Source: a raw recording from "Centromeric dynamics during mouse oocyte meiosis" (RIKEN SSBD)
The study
Confocal time-lapses of mouse oocytes in meiosis, concerned with SUMO, PIAS ligases, Sgo2 and PP2A at centromeres, and with centromeric cohesion. The set includes Sgo2+/+ and Sgo2-/- oocytes expressing mNeonGreen-CENP-C, and Sgo2-/- oocytes expressing mNeonGreen-PIAS1-CENP-C.

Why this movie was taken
It is one recording of many, and the record does not state its particular purpose. The oocyte is listed as Sgo2+/+ and expresses mNeonGreen-CENP-C without PIAS1. Left panel: maximum projection of 21 planes 1.2 µm apart, so depth is lost; green is mNeonGreen-CENP-C (CENP-C targets kinetochores), magenta is H2B-mCherry (chromosomes). Right panel: transmitted light, middle plane only. Field 30 µm, 0.068 µm per pixel; 243 frames about 1.81 min apart, 0 to 437.5 min from the start of the recording; 22 frames are missing and black. It is one of two recordings in the session, probably consecutive parts. The stage at the first frame is not recorded. Whole-field jumps are probably microscope re-centring. Images are smoothed, contrast is fixed, and bleaching is uncorrected.

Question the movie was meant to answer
Not stated; presumably, how do the chromosomes and their CENP-C signals behave over time in an Sgo2+/+ oocyte expressing mNeonGreen-CENP-C?

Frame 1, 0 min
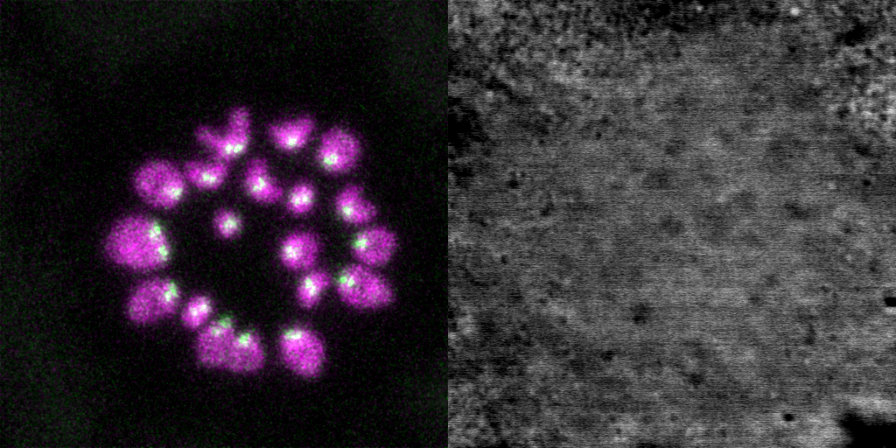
This is a mouse oocyte in meiosis, whose 20 homologous pairs condense and separate in two rounds. CENP-C marks the kinetochore-bearing centromere, which in the mouse sits at one end of each chromosome. H2B-mCherry marks chromatin. It is known from other work that Sgo2, with PP2A, shields centromeric cohesin from separase in anaphase I, so sisters stay joined as dyads until anaphase II [PMC5612927]. This Sgo2+/+ cell, presumably a reference, should show whether paired centromeres and chromosome alignment hold over hours.

The chromosomes are condensed and individual, with no nucleus around them, so the oocyte is in an M phase. They form a rough ring round a largely empty centre, mostly with centromeres inward and arms outward, as on a spindle seen roughly end-on. The spindle is unlabelled, but the granule-poor cytoplasm in transmitted light fits one. Such a ring resembles the prometaphase belt of meiosis I; live imaging of mouse oocytes found no belt in meiosis II [PMC6680117]. Meiosis I is thus my preferred reading.

I count about 20 close CENP-C doublets, each two foci roughly 0.5 to 0.7 µm apart, probably homologous kinetochores of one bivalent overlapping along the line of sight. At one doublet two arms splay into a V, as in a bivalent with a chiasma near its centromeres, although a dyad with parted arms could look similar. Meiosis II remains possible; later stretching or segregation would decide.

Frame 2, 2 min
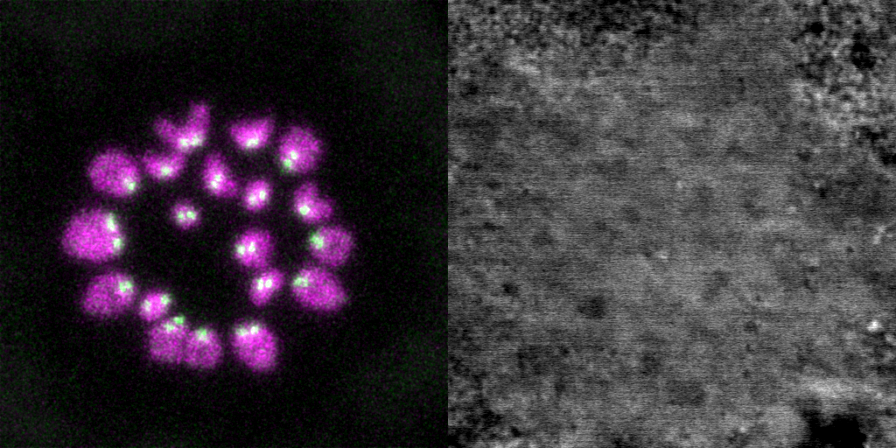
The chromosomes hold their place on what is probably a stable spindle over these two minutes. The whole ring shifts by nearly 3 µm, but granules and dark cytoplasmic patches in transmitted light move about the same way, so this is re-centring or oocyte drift, not spindle migration. Within the ring, neighbours keep their order, centromeres still mostly face inward, and the V-shaped chromosome persists.

The CENP-C doublets themselves are restless. Two inner pairs that were almost merged now resolve into two foci about 0.7 µm apart, and the pair on a small chromosome at the ring's lower inner edge widens from about 0.6 to roughly 1.2 µm, while another becomes less distinct. Kinetochores probably stretch and tilt as microtubules pull on them, though depth-collapsed tilt alone could explain this. No pair parts for good, so there is no sign yet of cohesion loss or anaphase, and the meiotic stage is not settled.

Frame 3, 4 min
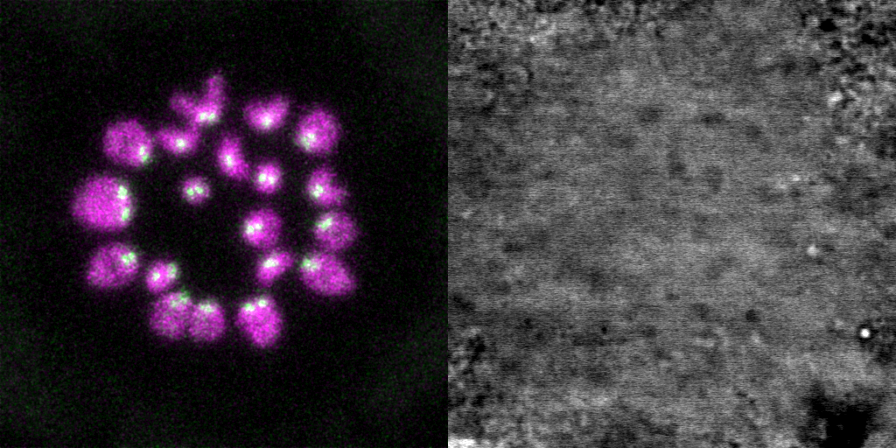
The chromosomes still hold together as one array, with no sign of anaphase. After the overall shift of nearly 2 µm is allowed for, the ring turns by a few degrees while keeping its neighbour order. That fits a spindle twisting about its long axis, seen roughly end-on, or simply the oocyte rolling; the cytoplasm gives too few traceable landmarks to decide.

CENP-C spacing goes on fluctuating without direction. Two inner doublets that were resolved now blur together, while one on the ring's far side splits into foci about 0.5 µm apart. Such reversals suggest tilting kinetochores, with cohesion intact. The small chromosome that had widened stays near 1.2 µm, so its stretch or tilt lasts longer.

I count 19 distinct bodies. The largest carries two elongated CENP-C patches about 1.5 µm apart, so it may be two overlapping chromosomes, making 20. Meiosis I bivalents and meiosis II dyads would both number 20, so the stage stays open.

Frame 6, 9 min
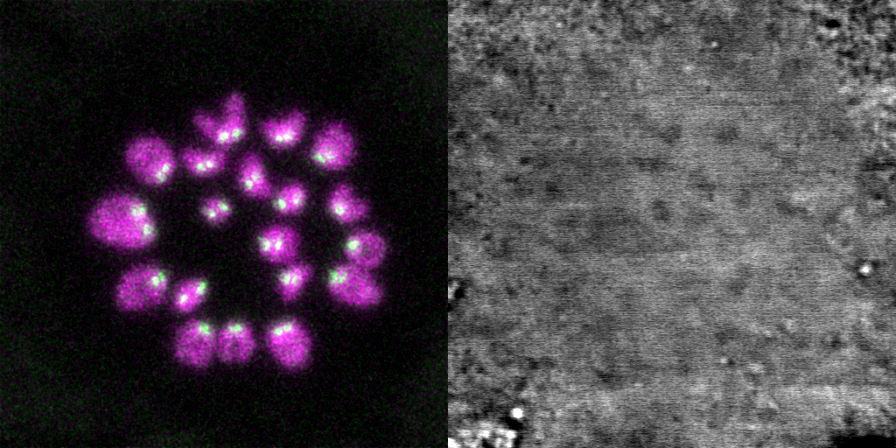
The chromosomes remain in the same neighbour order, still 19 distinct bodies, so the spindle, presumably still under tension, holds its array without anaphase.

The CENP-C doublets behave less independently than I suggested earlier. Several inner pairs, and the one at the V, swing together: their axes lie roughly parallel at 4 min, turn steeply by 5 to 7 min, then partly return by 9 min, while the ring itself hardly rotates. If each pair's kinetochores face opposite poles along the line of sight, a slight shared rocking of the spindle would explain this; drift during the depth stack could mimic it. The largest body keeps its own axis, so not every pair follows.

Spacing also grows: the pair on the small chromosome narrows briefly, then reaches about 1.5 µm, and two inner pairs reach about 1 µm. Both foci still share one chromatin body, so stronger tilt or stretch is likelier than lost cohesion. Sister pairs in meiosis II and homologous pairs in meiosis I could both do this.

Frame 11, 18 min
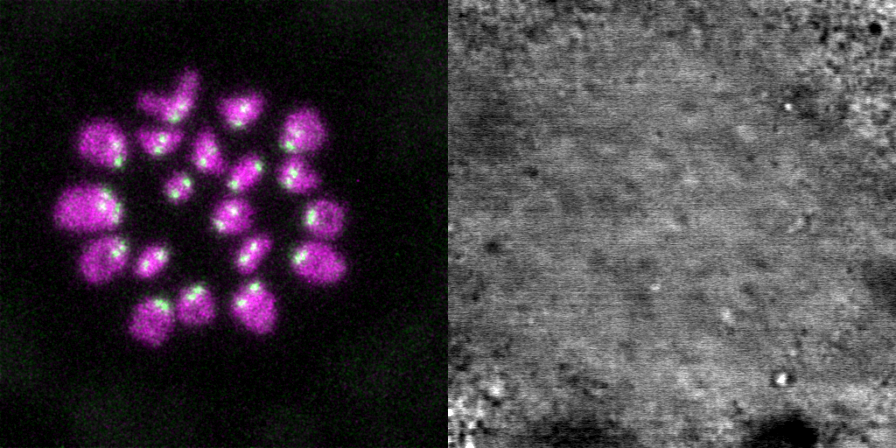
The oocyte still holds its chromosomes as one array of 19 countable bodies, with no sign of anaphase, but several CENP-C pairs open further. The clearest is an inner chromosome whose foci part from about 1.2 to 2 µm, mostly between 11 and 13 min, and then stay apart. Its chromatin lengthens between them, so the pair remains physically linked. Many pairs also swing toward one steeper diagonal, with a brief reversal at 13 min. A shared tilt of the spindle axis would show more of each pair's true spacing, and the nearly unchanged ring outline means any tilt is small.

Foci at opposite ends of one stretched body suit a bivalent with homologous kinetochores pulled apart, which strengthens meiosis I; a stretched dyad is not excluded, since sister centromeres reach 1.6 ± 0.2 µm at metaphase II [PMC6680117].

Chromosomes also slip sideways: the largest closes on one neighbour, while two formerly touching pairs of bodies loosen.

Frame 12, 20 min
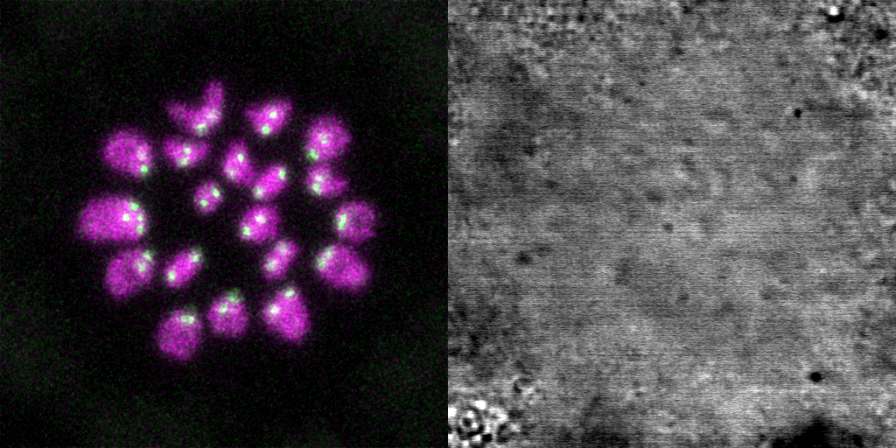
A second inner chromosome now stretches, while the oocyte keeps its array of chromosomes and shows no anaphase. Its two CENP-C foci part from about 1.2 to 2 µm in under two minutes. Its chromatin lengthens with them and stays continuous, so it resembles the chromosome that opened earlier and has held near 2 µm. A pair at the ring's lower edge also widens, from about 0.6 to 1.1 µm, but most other inner pairs barely change. A shared spindle tilt is therefore a poor explanation. Individual chromosomes probably respond to microtubule pull or tilt separately, with linkage intact. Repeated stretching supports my lean toward bivalents without proving it.

The largest body now resolves four CENP-C foci, apparently two pairs each just under 1 µm apart. That strengthens the view that it is two overlapping chromosomes, bringing the count to 20, although one bivalent with resolved sister kinetochores could also show four.

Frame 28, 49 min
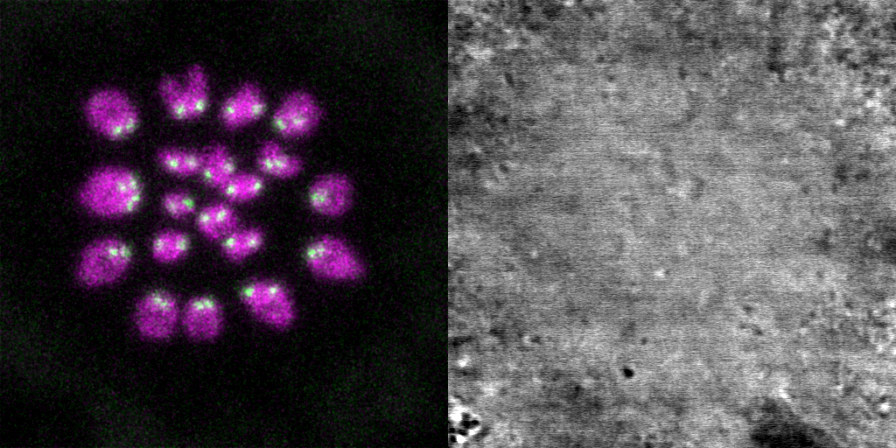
The oocyte still holds its chromosomes aligned without anaphase, but the inner ones gather. Relative to the rim, those nearest the V-shaped chromosome and the small central one move inward by roughly 1.5 µm, so several now touch, while 19 bodies remain countable. Chromosomes probably slide sideways on the spindle as motors and crowding arms push them, though the cause is not visible. In meiosis I, such invasion of the belt's empty centre precedes the metaphase plate [PMC6680117].

CENP-C pairs also stretch reversibly. Several widen together by 34 min, the lower inner pair to about 2.3 µm and the small central chromosome's to about 1.8 µm, then narrow to about 1.1 and 0.9 µm by 40 min. Some reopen by 49 min, when most pairs lie along a similar, flatter axis whichever way their arms point. Such shared direction and timing fit a rocking spindle, so I dismissed tilt too readily at 20 min; individual stretching may add to it. Re-closure indicates that the links within each pair still hold. A projected spacing above 2 µm is wide for cohered sister centromeres, so chiasma-linked homologues, hence meiosis I, remain the likelier reading.

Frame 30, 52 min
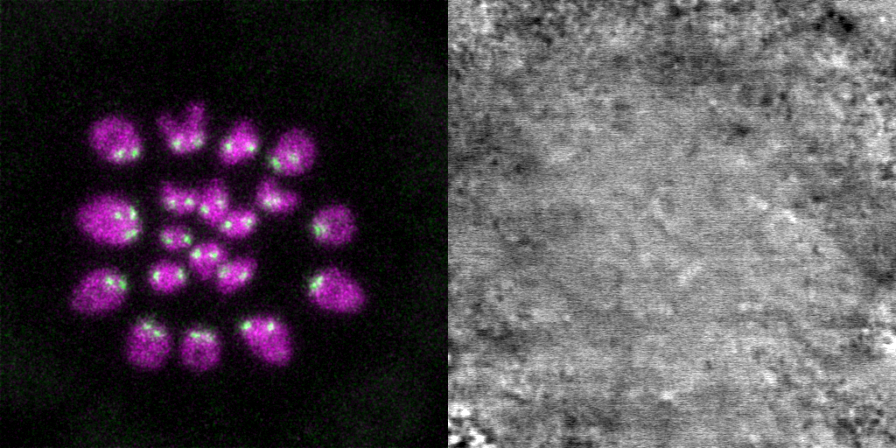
The oocyte keeps its chromosomes aligned with no anaphase, but most CENP-C pairs swing together and back within four minutes. Inner pairs lying flat at 49 min tilt to a shared diagonal at 51 min and are mostly flat again by 52 min. Several rim pairs, including the V's, follow, while the ring's layout hardly turns and most spacings stay near 1.1 to 1.8 µm. This suggests that each pair's foci lie at different depths, facing opposite poles, and that the spindle tips briefly. The array also moves 1 to 3 µm between frames, so drift during the depth stack may contribute, and I would not read these swings as pulling on individual chromosomes.

An inner chromosome on the side of the cluster away from the largest body also shows two splayed arms with both foci at their junction. Like the V, it fits a bivalent whose homologues are joined close to their centromeres and seen nearly end-on; a dyad with parted arms would look similar, so it does not settle the stage.

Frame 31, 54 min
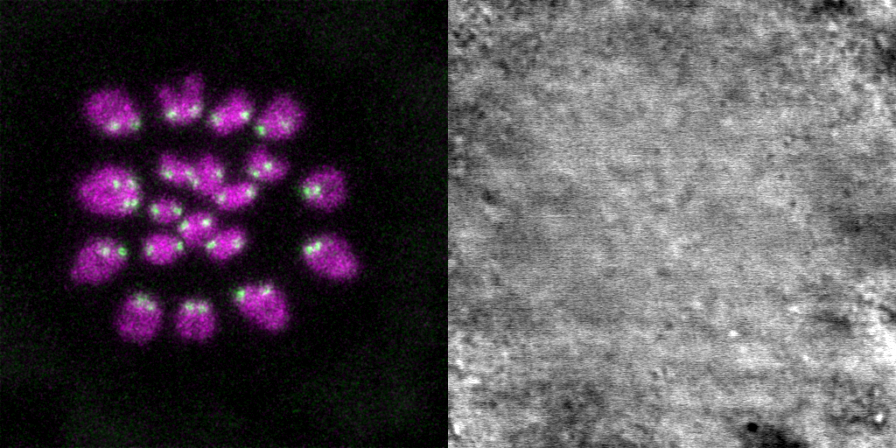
The oocyte still holds its 19 countable bodies aligned, with no sign of anaphase, while most CENP-C pairs widen together along the same axis in under two minutes. Seven inner pairs, from about 1.1 to 1.6 µm, reach about 1.3 to 2 µm, and several rim pairs widen by 0.2 to 0.5 µm; two at the ring's lower edge hardly change. Chromatin remains continuous between the foci.

Individual pulling would hardly give one shared direction. The array also narrows slightly along that axis, by roughly 0.5 to 0.7 µm, but not across it. A tipping spindle would both expose the depth spacing of opposed kinetochores and foreshorten the plate, so this favours tilt over drift during the stack, though the narrowing is small and uneven.

The largest body's four foci form two pairs lying along the shared axis, fitting two overlapping chromosomes and a total of 20. The stage stays open.

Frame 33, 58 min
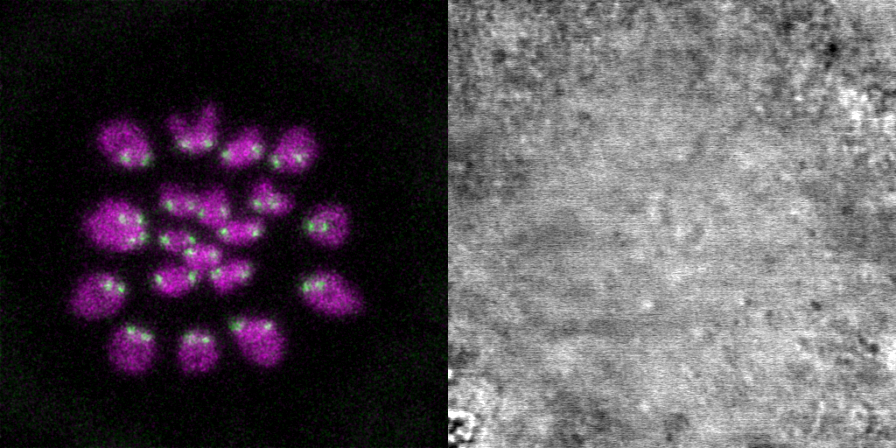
The oocyte keeps all 19 countable bodies aligned in the same neighbour order, with no anaphase, and the widening seen at 54 min lasts instead of snapping back. Five of the eight inner CENP-C pairs open a further 0.1 to 0.3 µm, reaching about 1.7 to 2.2 µm, while two pairs at the ring's lower edge, which had hardly responded, reach only about 1.0 to 1.2 µm. Their foci still share continuous chromatin, so the linkage probably holds under steady tension. Wider inner than rim pairs fit other mouse oocyte work, in which chromosomes entering the inner spindle equator in meiosis I stretch earlier than those left outside [PMC12457643]. Several inner pairs also swing by 10 to 20 degrees toward a flatter common axis.

The ring's centre-to-centre spans stay within about 0.3 µm, so the slight narrowing I used at 54 min as evidence for tilt does not continue. A tipped spindle remains plausible, but that support was weak.

The V's arms look more clearly parted, while its two foci stay about 1.6 µm apart. The inner two-armed chromosome keeps its foci near the junction. Neither shape separates a dyad from a bivalent with a chiasma near its centromeres.

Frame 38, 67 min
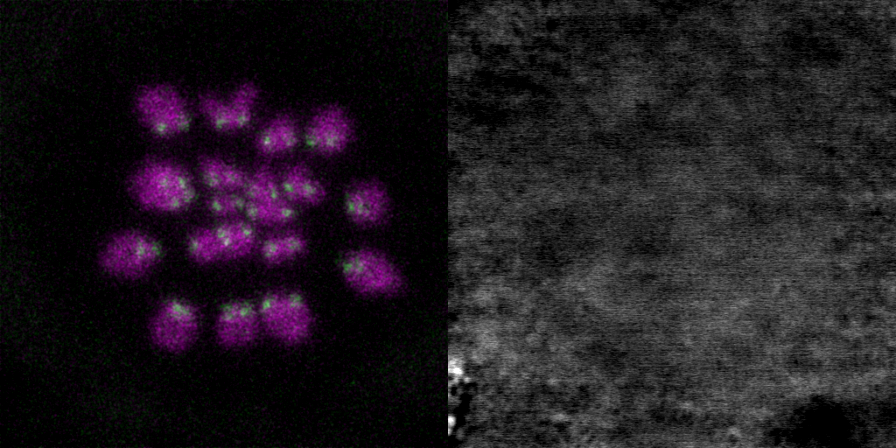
The oocyte keeps its 11 outer and 8 inner bodies aligned, with no anaphase, but the inner chromosomes change neighbours. The small central chromosome leaves the gap between its neighbours and presses against the lower inner one by 63 min, then stays there. The body above it ends nearer the chromosomes on the V side, so by 67 min a group of five is separated from the lower three by a clearer gap. The outer order holds, although two lower outer bodies now touch. Shifts of about 1 µm without pole-to-pole parting suggest that chromosomes slide past one another within the plate, probably through spindle forces and crowding; depth overlap could exaggerate the contacts.

The CENP-C pairs swing at 60 min and largely return at 61 min, while many inner spacings stay near 1.7 to 2.3 µm, so linkage seems intact. The V persists with both foci at its base, about 1.6 µm apart. Fluorescence and transmitted light both dim, so the weaker CENP-C probably reflects optics, not kinetochore loss.

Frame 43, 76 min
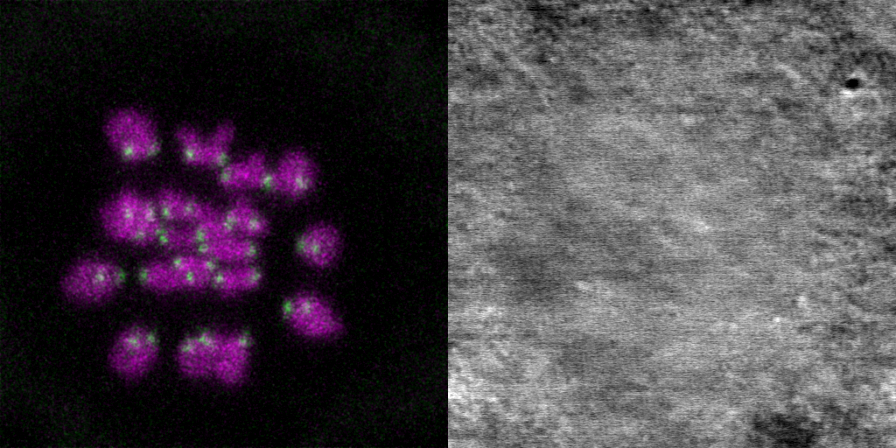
The oocyte still holds its chromosomes in one array with no anaphase, but the spindle probably tips further, showing the chromosomes more from the side. From about 71 min, most inner CENP-C pairs open along one flat axis: the widest goes from about 2.3 to 3.2 µm and the lower inner pair beside the gap from 2.1 to 2.5 µm after a brief narrowing. The V's foci widen from about 1.6 to 2.2 µm. The outer ring also narrows along this axis by roughly 0.5 to 1.4 µm, but hardly across it, which supports tipping over pulling alone; early anaphase would not explain that narrowing.

Several inner chromosomes now appear as rods with one CENP-C focus at each end and continuous chromatin between, as expected of bivalents whose homologues are still linked. The widest spacing is about twice the 1.6 ± 0.2 µm reported between sister centromeres at metaphase II [PMC6680117], so meiosis I is now clearly favoured, and the opening V also behaves as a bivalent. Overlapping inner bodies could still confuse some pairings.

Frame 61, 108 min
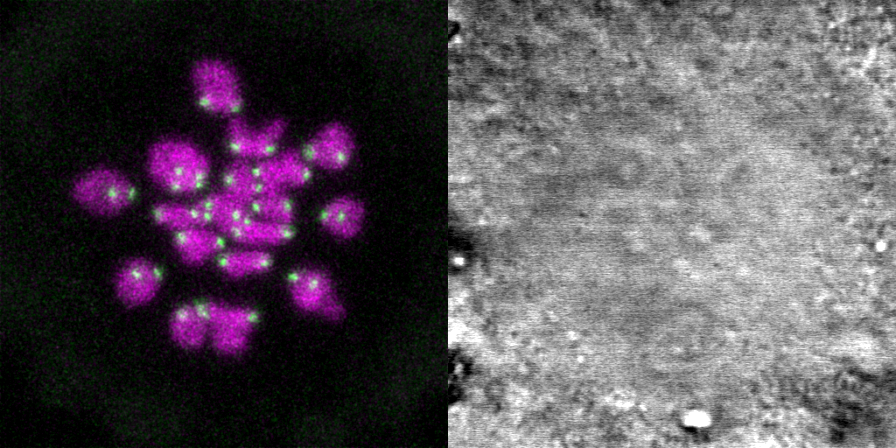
The oocyte still has no anaphase, but its chromosomes rearrange within the array. The side carrying the V and the largest body turns by about 25 to 30 degrees, while the opposite side turns only 5 to 10, so the array shears as well as rotating. The rim chromosome beside the V slips inward, mainly between 81 and 92 min, and later overlaps the inner group. That breaks the outer order I had called stable. The three lower inner chromosomes overlap in one streak by about 81 min, remain packed to about 98 min, then separate into distinct rods by 101 to 108 min, so their contact was crowding or overlap, not a lasting link. Spindle forces probably drive this sliding.

CENP-C axes tilt together around 92 min and flatten again. Several rods still carry foci at both ends, about 2.5 to 3.4 µm apart, with continuous chromatin between them. The outer ring does not narrow further along that axis, so increasing spindle tip is less secure than I suggested. The persistent rods favour linked bivalents, hence meiosis I; the V fits a bivalent with a chiasma near its centromeres.

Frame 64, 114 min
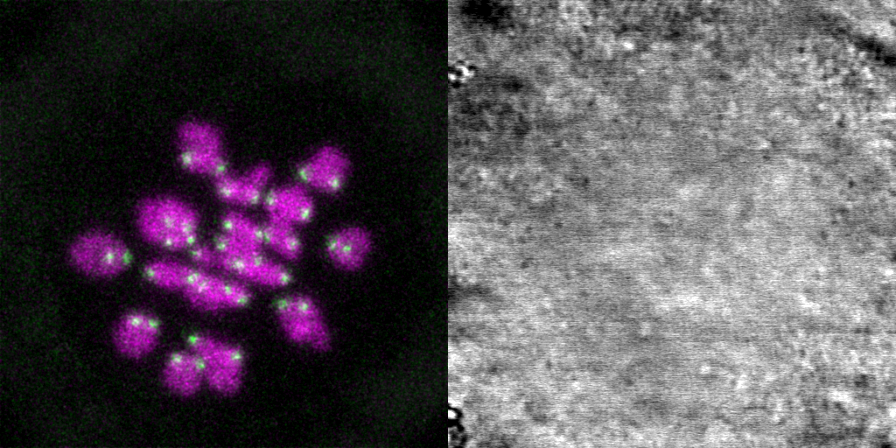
The oocyte still shows no anaphase, but its chromosomes slide and pack within the array. The three lower inner chromosomes, separate at 108 min, line up into one overlapping streak by 112 min and remain so. The rim chromosome beyond the V also moves in until it touches the V. The array shortens from about 16 to 14.7 µm between that chromosome and the touching pair opposite, while its other span hardly changes.

CENP-C axes tilt together by about 20 degrees at 112 min and partly return by 114 min, while shortening continues. The swing could be brief spindle rocking, but it does not explain all the packing; sliding by spindle forces is likelier.

Most spacings hold: the longest inner rod stays near 3.2 µm. In the touching rim pair, the crowded foci at their contact resolve into one per body, leaving pairs about 1.5 and 3.1 µm apart. Such wide separation on one rim body, with chromatin continuous between, modestly supports linked bivalents and meiosis I.

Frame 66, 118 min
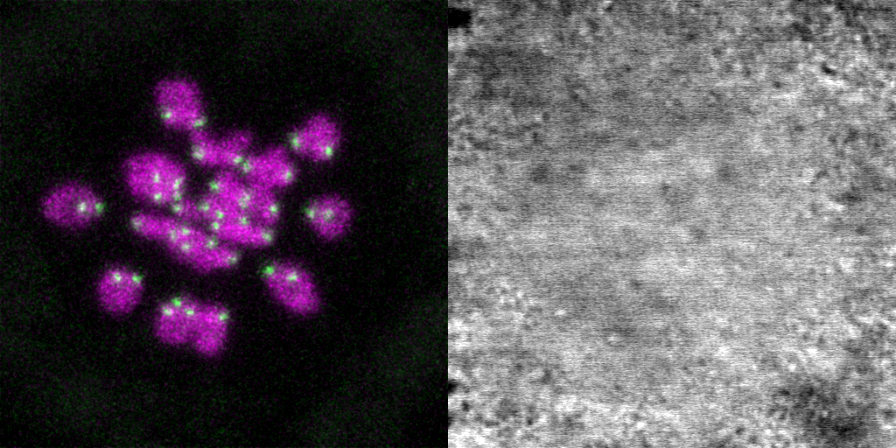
The oocyte still holds its chromosomes without anaphase, and the packing I described stops. Between the rim chromosome beyond the V and the touching pair opposite, the array stays near 15 µm, and that rim chromosome pulls slightly clear of the V. Meanwhile a small inner chromosome, still set apart at 116 min, overlaps its neighbours by 118 min, and the left member of the touching pair shifts about 1 µm inward past its partner. Chromosomes probably keep jostling sideways on the spindle, with no net compaction.

Several inner CENP-C pairs widen along a similar flat axis: the V's goes from about 2 to 2.6 µm, and the longest rod's from 3.2 to about 3.4 µm. Rim pairs change little. The lower streak resolves six foci, readable as three nearly parallel pairs about 2.6 to 3.3 µm apart, each spanned by chromatin. That suggests side-by-side bivalents under tension with their links intact, modestly favouring meiosis I, though overlap leaves the pairings uncertain.

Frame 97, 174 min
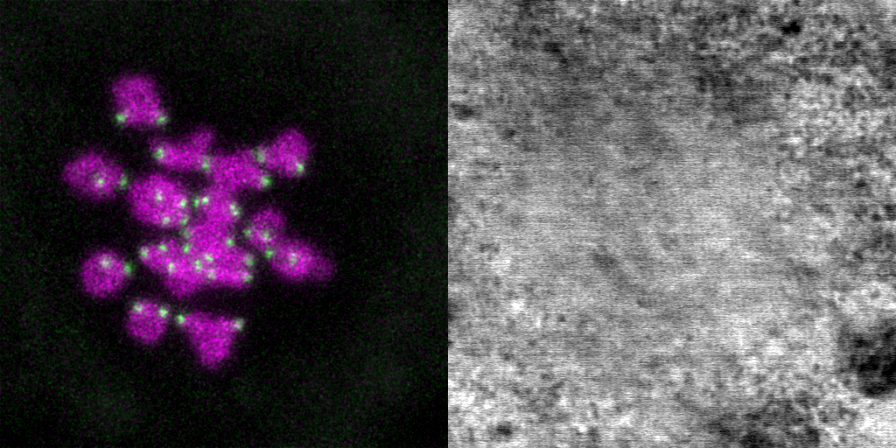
The oocyte keeps its chromosomes linked, with no anaphase after another 56 minutes, and one rim chromosome now gives the clearest evidence yet for meiosis I. The right member of the formerly touching pair separates from its partner, clearly by 174 min. It forms a triangle, with CENP-C foci at two inner corners nearly 4 µm apart, up from about 3.1, and joined arms pointing outward. A bivalent held by distal chiasmata would look like this; cohered sister centromeres at metaphase II sit only about 1.6 µm apart [PMC6680117].

On that reading, each focus is probably a fused sister-kinetochore pair, and arm cohesion distal to the chiasmata holds the homologues together.

The array narrows along the shared CENP-C axis by roughly 2 to 3 µm, as the left rim chromosome moves inward between 155 and 165 min, and changes little across it. The small right one slides against its lower neighbour by 155 min. Several pairs, including the V's (2.7 to 3.2 µm), also widen. Further spindle tipping plus sideways sliding fits; the inner core is too overlapped to count.

